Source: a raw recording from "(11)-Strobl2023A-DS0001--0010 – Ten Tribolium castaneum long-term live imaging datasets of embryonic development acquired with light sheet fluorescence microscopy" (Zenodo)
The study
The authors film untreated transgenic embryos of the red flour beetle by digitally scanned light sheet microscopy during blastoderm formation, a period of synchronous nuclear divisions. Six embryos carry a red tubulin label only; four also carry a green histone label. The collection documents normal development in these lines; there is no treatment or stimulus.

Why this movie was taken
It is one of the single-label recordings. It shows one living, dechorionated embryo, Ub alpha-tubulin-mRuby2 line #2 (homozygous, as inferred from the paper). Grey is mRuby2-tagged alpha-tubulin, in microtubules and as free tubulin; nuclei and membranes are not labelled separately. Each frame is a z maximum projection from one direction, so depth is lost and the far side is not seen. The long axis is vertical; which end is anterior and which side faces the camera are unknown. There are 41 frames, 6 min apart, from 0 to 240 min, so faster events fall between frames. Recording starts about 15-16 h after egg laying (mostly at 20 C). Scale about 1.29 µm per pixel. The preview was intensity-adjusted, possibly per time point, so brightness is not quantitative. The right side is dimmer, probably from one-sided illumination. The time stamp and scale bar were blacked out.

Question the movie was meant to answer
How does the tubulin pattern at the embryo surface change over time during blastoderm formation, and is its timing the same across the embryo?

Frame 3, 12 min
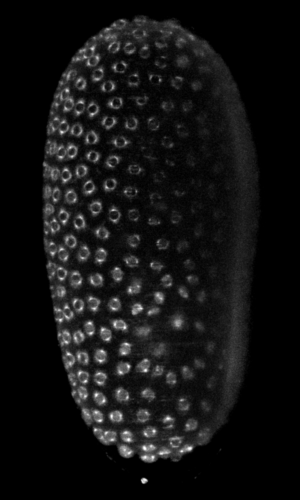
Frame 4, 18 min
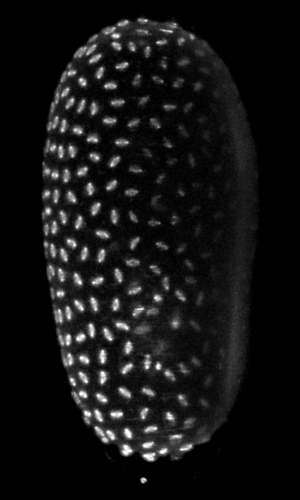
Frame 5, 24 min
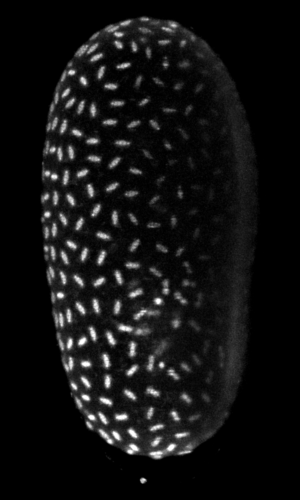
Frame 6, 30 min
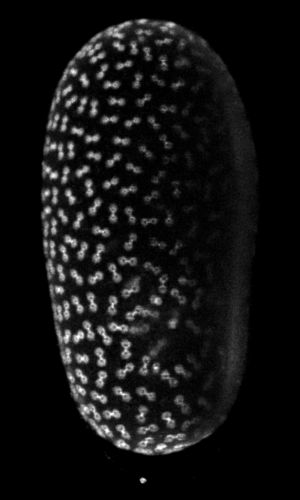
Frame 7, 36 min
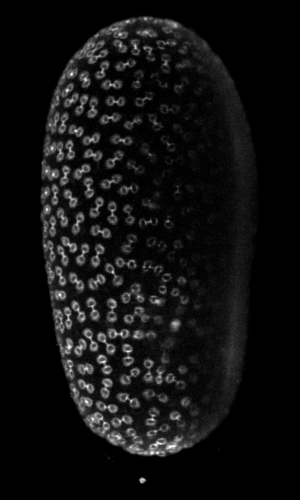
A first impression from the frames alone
The region that leads mitosis changes each round, and the pole that led the first division finishes last in the third. Seen: at 12 min nuclei near the sparse pole have admitted tubulin while the far end still has dark-centred rings. At 84 min a broad belt between mid-embryo and that pole leads. At 192-204 min spindles have spread from mid-embryo toward both poles, and the former leading pole still has spindles at 210-216 min when the belt has bridged daughters. Known: in other insect syncytia mitotic waves spread through shared cytoplasm by Cdk1 activity or by graded local timing. Inference: the order is not a fixed positional clock inherited from the first division, so either the pacemaker moves or local cycle length changes between rounds. The earlier summary states that two other recordings of this line run from poles to middle in the third division, so direction may vary between embryos. The first lead is at most about one frame, which makes the reversal weaker than the third wave itself.

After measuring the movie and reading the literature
Leading egg end divides last two rounds later
In one of four beetle eggs, the end whose nuclei entered division a few minutes early in the first filmed round was the last to divide two rounds later; a second egg changed its leading end in another way, and two kept the same end ahead.

What could not be tested comes first: with 6 min frames, one view and no cell-cycle sensor, the cause is open, and the true origin may lie on the hidden side. The full reversal is seen in 1 of 4 embryos.

Early beetle embryos are a single cytoplasm in which many nuclei divide almost together. Does one region always go first? In DS0001 it does not. In the first filmed round, nuclei at the end beside a sparse patch fill with tubulin while those at the other end are still dark-centred rings, and their daughters reform rings earlier. Measured in four separate image strips without the outermost bands, this end is 4.9 min ahead of the other, less than one frame. In the second round a broad belt leads; the same end now trails the middle by 2.0 min but still precedes the opposite end by 2.4. In the third it trails the middle by 8.8 min and the opposite end by 3.8. Every one of these signs holds in all four strips. By eye, spindles appear in the belt at 186 min and spread both ways, and the former leader still has spindles at 210-216 min. An artificial 6 min delay is recovered.

The other embryos limit the claim. DS0003 also reverses its two ends (-3.4 to +17.3 min between rounds 2 and 3), but its middle is last. DS0002 and DS0004 keep the same end ahead in all three rounds. The spread widens from the second to the third round in 4 of 4, but from the first to the second in none. The first reader was right that two other embryos run poles to middle in the third round.

The simplest account of DS0001, an inference at 0.45, is that regions differ in cycle length, so a small initial lead is overrun: the leader loses phase in both intervals. The second lag map predicts the third in DS0001 and DS0004 but not in DS0002 or DS0003. A new initiation site is the main rival and may be needed for DS0003. Nuclear spacing has the wrong sign in DS0001, though the other three lean the way a density effect would.

The source paper (PMC10602009) names 'synchronous division waves' but, in the passages read, gives no direction. Waves from both poles, not always simultaneous and slowing each cycle, are established in Drosophila (PMC3813724; PMC8641897). Mitotic waves are therefore known; a middle-out final wave and a leader that becomes last were not found in ten searches of open papers. Closed Tribolium papers were not reachable. This is a modest, testable lead.

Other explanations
1. New or moving initiation sites with propagating waves. For: continuous fronts in round 3; DS0003 gains a strong top origin. Against: the gradual phase loss in DS0001 does not require it. Not separable at 6 min. 0.35.

2. Local nuclear density sets cycle length, as in the cricket. Against: spacing before round 3 against lag gives Spearman 0.24, -0.52, -0.46, -0.40 in DS0001-0004. The negative values in three embryos mean that sparser regions divide earlier, which is the direction this rival predicts, but they are moderate, fall to -0.53, -0.27, -0.26 without end bands, and DS0001 itself has the opposite sign. So it may contribute in three embryos but does not explain the DS0001 reversal. 0.12 for DS0001.

3. Incomplete view. The true leader may be on the hidden side; DS0003 frame 36 has an oblique front. This would change the named origin, not the visible reversal. 0.3 that it changes the leader.

4. Artefact of display, projection, foreshortening or sampling. Against: read from morphology within single frames, same sign in 4/4 strips without end bands, injected shift recovered. Under 0.03 for round 3, about 0.08 for round 1.

5. A fixed temperature or light gradient. Predicts one fixed order per embryo: broken in DS0001 and DS0003, not excluded in DS0002 and DS0004. 0.05.

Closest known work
NEAREST: PMC3813724 (opened, passages read). Drosophila syncytial embryos show two mitotic wavefronts, one from each pole, not necessarily starting together; wave speed falls to about 0.71 per cycle. Same: waves, poles not simultaneous, last round most spread (DS0003 and DS0004 run poles to middle). Left as new: a middle-out final wave and a leading end that becomes last, both in one beetle embryo (DS0001).

PMC8641897 (opened, passages read). Drosophila waves usually start at both low-density poles; in a small number of wild-type embryos one wave crosses the whole egg. Same: variation between embryos. Differs: no change of order between rounds in the passages read.

PMC9259616 (opened, passages read). In the cricket, cycle length rises with local density and synchrony decays. Same: local cycle-length differences. Differs: DS0001 does not follow density.

PMC12705995 (opened, passages read). One Tribolium embryo had an 'atypical proliferation pattern during the 12th synchronous division wave'; no direction given in those passages.

PMC6047830 (opened, no match for division terms). PMC13313101 (abstract only): graded cellularization in an ant, not mitosis. The Cdk1-wave papers of Deneke and Vergassola were seen only as citations.

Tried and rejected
- Two automated centre/ring scores around blob peaks were rejected: they called clear interphase rings 'filled' because peaks landed on ring rims. Their numbers and p values, some of which would point the other way in round 1, are not used. A contour-based score passed on frames 4, 15 and 16 but segments few nuclei in interphase and at the poles.
- Density as the cause in DS0001: opposite sign.
- A fixed order shared by all embryos: rejected by DS0001 against DS0004.
- Every embryo changes leader: rejected by DS0002 and DS0004.
- Spread grows at every round: not supported from round 1 to 2 in any of 4.

